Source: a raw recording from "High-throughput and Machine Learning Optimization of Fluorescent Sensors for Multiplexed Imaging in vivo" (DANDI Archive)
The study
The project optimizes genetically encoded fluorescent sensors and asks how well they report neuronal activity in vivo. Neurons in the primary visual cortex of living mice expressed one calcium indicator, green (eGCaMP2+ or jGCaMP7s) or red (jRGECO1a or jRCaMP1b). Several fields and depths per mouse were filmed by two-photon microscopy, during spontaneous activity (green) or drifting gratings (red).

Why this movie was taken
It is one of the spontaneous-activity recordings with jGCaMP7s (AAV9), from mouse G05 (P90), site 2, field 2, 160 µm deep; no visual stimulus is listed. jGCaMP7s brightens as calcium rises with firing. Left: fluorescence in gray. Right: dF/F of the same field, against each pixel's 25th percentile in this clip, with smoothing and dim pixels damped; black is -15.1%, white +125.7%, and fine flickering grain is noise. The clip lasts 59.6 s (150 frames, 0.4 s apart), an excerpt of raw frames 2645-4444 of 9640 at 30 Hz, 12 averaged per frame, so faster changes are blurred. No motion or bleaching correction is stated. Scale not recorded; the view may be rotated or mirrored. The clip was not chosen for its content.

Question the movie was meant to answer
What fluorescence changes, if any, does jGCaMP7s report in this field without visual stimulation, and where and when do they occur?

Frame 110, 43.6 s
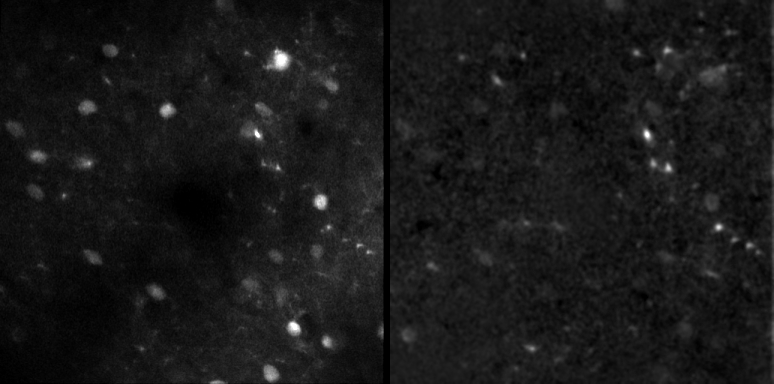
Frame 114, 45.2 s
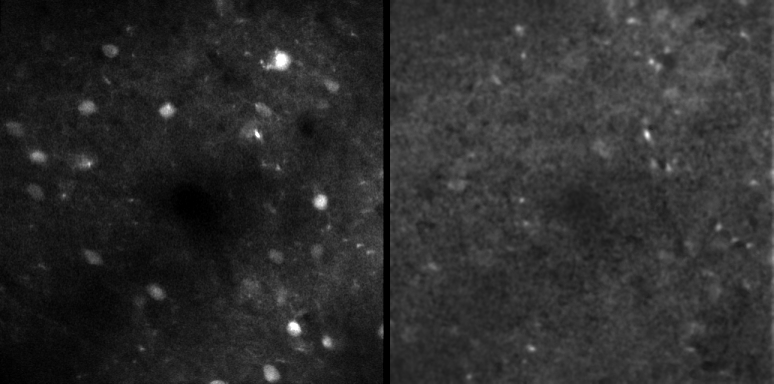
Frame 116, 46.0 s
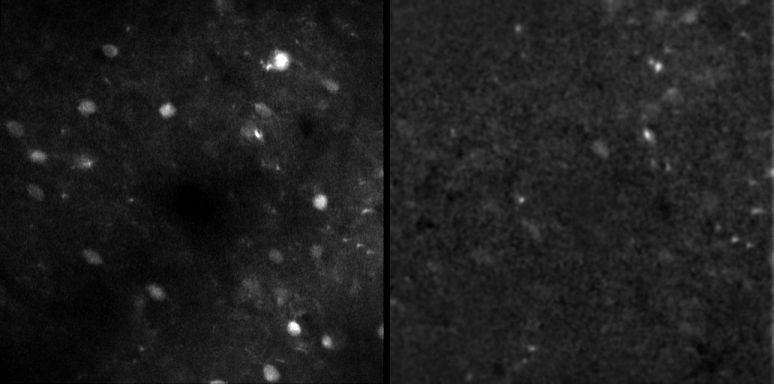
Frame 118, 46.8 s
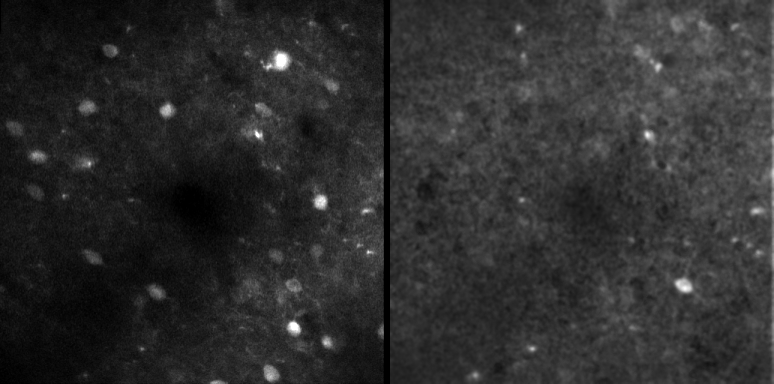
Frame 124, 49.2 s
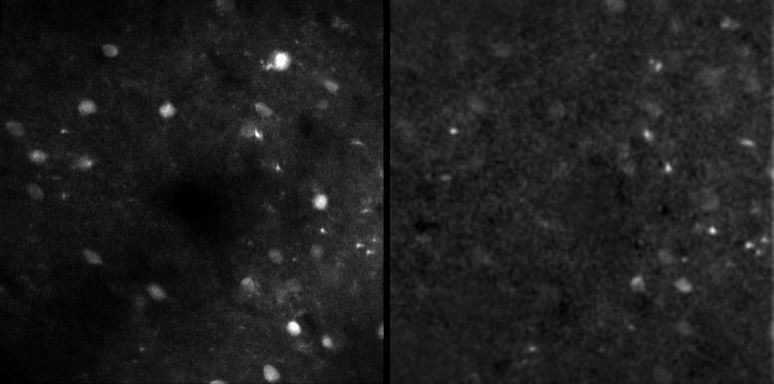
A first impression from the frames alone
Diffuse signal falls as abruptly as it rises, faster than the local calcium decays. Seen: the diffuse dF/F is low at 44.0 s, high at 45.2-45.6 s, largely gone by 46.0 s and high again by 46.8 s, while puncta keep their own time courses. The earlier measurements put the fall near 10% dF/F in 0.4 s, added about equally over and beside somata, whereas isolated puncta take 2-3 s to halve. Known: coherent neuropil fluctuations occur in mouse visual cortex, and jGCaMP7s decays slowly. Inference: neuropil calcium is likely, but a fall this fast needs either a very brief component, many thin processes clearing quickly, or an additive optical part such as stray light. No single explanation covers both the additivity and the speed.

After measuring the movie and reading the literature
Background glow falls as fast as it rises
The haze of calcium signal between nerve cells in a mouse's visual cortex can drop by about a tenth in under half a second across the whole view; this behaves like nerve-fibre signal and not like stray light, though its cause was not recorded.

Between the cell bodies lies a haze of fine axons and dendrites whose glow rises and falls together over the view. The reader is right that it falls abruptly: around 45-46 s it goes 904, 880, 796, 873, 905 raw units, an 11.7% drop within one 0.4 s frame, with noise of 0.24 units. Falls and rises above 6% are equally common, 33 and 31. Abrupt falls appear in 5 of 5 other movies: three of the same mouse, two of a mouse with another sensor.

What could not be tested comes first: there was no electrical or behavioural record, no full-rate frames, no flyback, and no measured resting glow. The cause is therefore inferred.

The reader's puzzle was that the change looks additive, like stray light, yet is too fast for a slow indicator. Neither half holds fully. The change shrinks in dark tissue and grows with local neuropil brightness, so it is not one offset. Nor is it laser gain or blood absorption: in the jGCaMP7s mouse 113 of 120 somata fail to follow a gain change, and in the 15 largest falls of this clip the field drops 17.2% while soma contrast drops 1.2%. Static structure keeps its contrast, which speaks against axial motion. Neuropil light spilling over somata fits. In the eGCaMP2+ mouse the gain test did not decide, so this claim is limited to four movies of one mouse.

The speed depends on where rest lies. If the clip minimum is rest, 34 of 149 steps are too fast even for a 0.77 s half-time, the fast tail (p10) of puncta here; if rest lies halfway to display black, none is. With the median punctum, 1.79 s, 15 steps are too fast even at display black. So the haze does outpace the typical punctum, perhaps because puncta keep firing (inferred). The published in vivo decay of the related GCaMP6s, 550 ms, would suffice.

The sensor comparison is mixed: haze memory is shorter with eGCaMP2+, but peak widths overlap, with one mouse each.

Averaging of 12 frames can only slow a fall. The excerpt and within-clip baseline did not make the fall, but they hide rest and so create much of the apparent kinetic paradox.

The best account is coherent neuropil calcium; that falls are short pauses over tonic activity is likely but untested. Coherent neuropil modulation in mouse V1 is published (PMC5519560). What remains is a technical caution: decay times read from dF/F with a within-clip baseline can be too short. A separate fast neuropil component is not excluded.

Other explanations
1) Stray light or detector offset. For: single-signed, almost equal over and beside somata. Against: change scales with local neuropil brightness. Lumen of main is 88% clipped at display black, so it is a weak test alone, but it stays 78% clipped even in the ten brightest frames. A small additive part is not excluded. About 2%.
2) Laser/PMT gain or blood absorption. For: slope roughly proportional to brightness in neuropil; soma regression in other3 is 0.20 (CI 0.13-0.31), not zero. Against: 113 of 120 jGCaMP7s somata. For eGCaMP2+ the test does not decide: gain index median 0.64 and 0.44, below 0.5 in only 39 of 79; regression 0.75 (CI -0.59 to 2.0) and 2.56 (0.21 to 5.86). About 3% for jGCaMP7s.
3) Axial motion. For: apparent shift correlates with the trace (-0.74), and static-template contrast tracks steps weakly in main (r 0.37). Against: shifts are 0.03-0.05 px, template contrast changes only -0.4% over the 15 largest falls and +0.6 to +1.0% in the other three, and pattern correlation in main never drops below 0.96. About 4%.
4) A distinct fast neuropil component. For: faster than the median punctum. Against: not needed if rest lies below the clip minimum. About 7%.

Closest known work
PMC5519560 (opened by keyword), the nearest: two-photon mouse V1 L2/3; stimulus-independent neuropil modulations highly coherent to at least 200 um, contaminating somata and vessel lumens (scale about 0.6). Same: coherent diffuse signal and contamination. Differs: OGB/GCaMP6s, gratings; no fall-time analysis in the passages read. It cites Kerr 2005 (not opened) for correlation of spontaneous neuropil signal with the electrocorticogram. Left as new: only the measured fall speed with jGCaMP7s and its dependence on the assumed resting level, a technical detail.
PMC6664352 (opened by keyword): in vivo GCaMP6s single-spike decay 550 ms; neuropil contamination of somata reflects local activity. Differs: related sensor, not jGCaMP7s.
PMC10060165 (opened by keyword): calcium transients particularly rapid in small structures; strong neuropil signal with jGCaMP8. Differs: sensor; no neuropil decay in passages read.
PMC5823956 (abstract only): out-of-focus neuropil contaminates cell signals.

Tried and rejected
Uniform offset. Common gain in 4 jGCaMP7s movies; the same test does not decide in eGCaMP2+, where somata stand out little from their surround. Axial motion through template contrast. Lateral drift. Noise (0.24 units). Scan-row banding (row residual SD 8 against step SD 45). Half-time measured to the clip minimum, rejected as a kinetic estimate because it assumes that minimum is rest. Positive control for decay: the method finds 0.35 s puncta in both eGCaMP2+ movies. 
Processing: averaging 12 raw frames blurs and can only slow a fall; contrast is fixed and the fall is in the left fluorescence panel, so dF/F is not its source; 8-bit steps of 16.6 units average out over the field. The excerpt and the 25th-percentile baseline do matter: they hide the true rest level and make decays look faster than they may be. A dropout of single raw frames could not be checked directly, but would scale somata too, which was not seen.

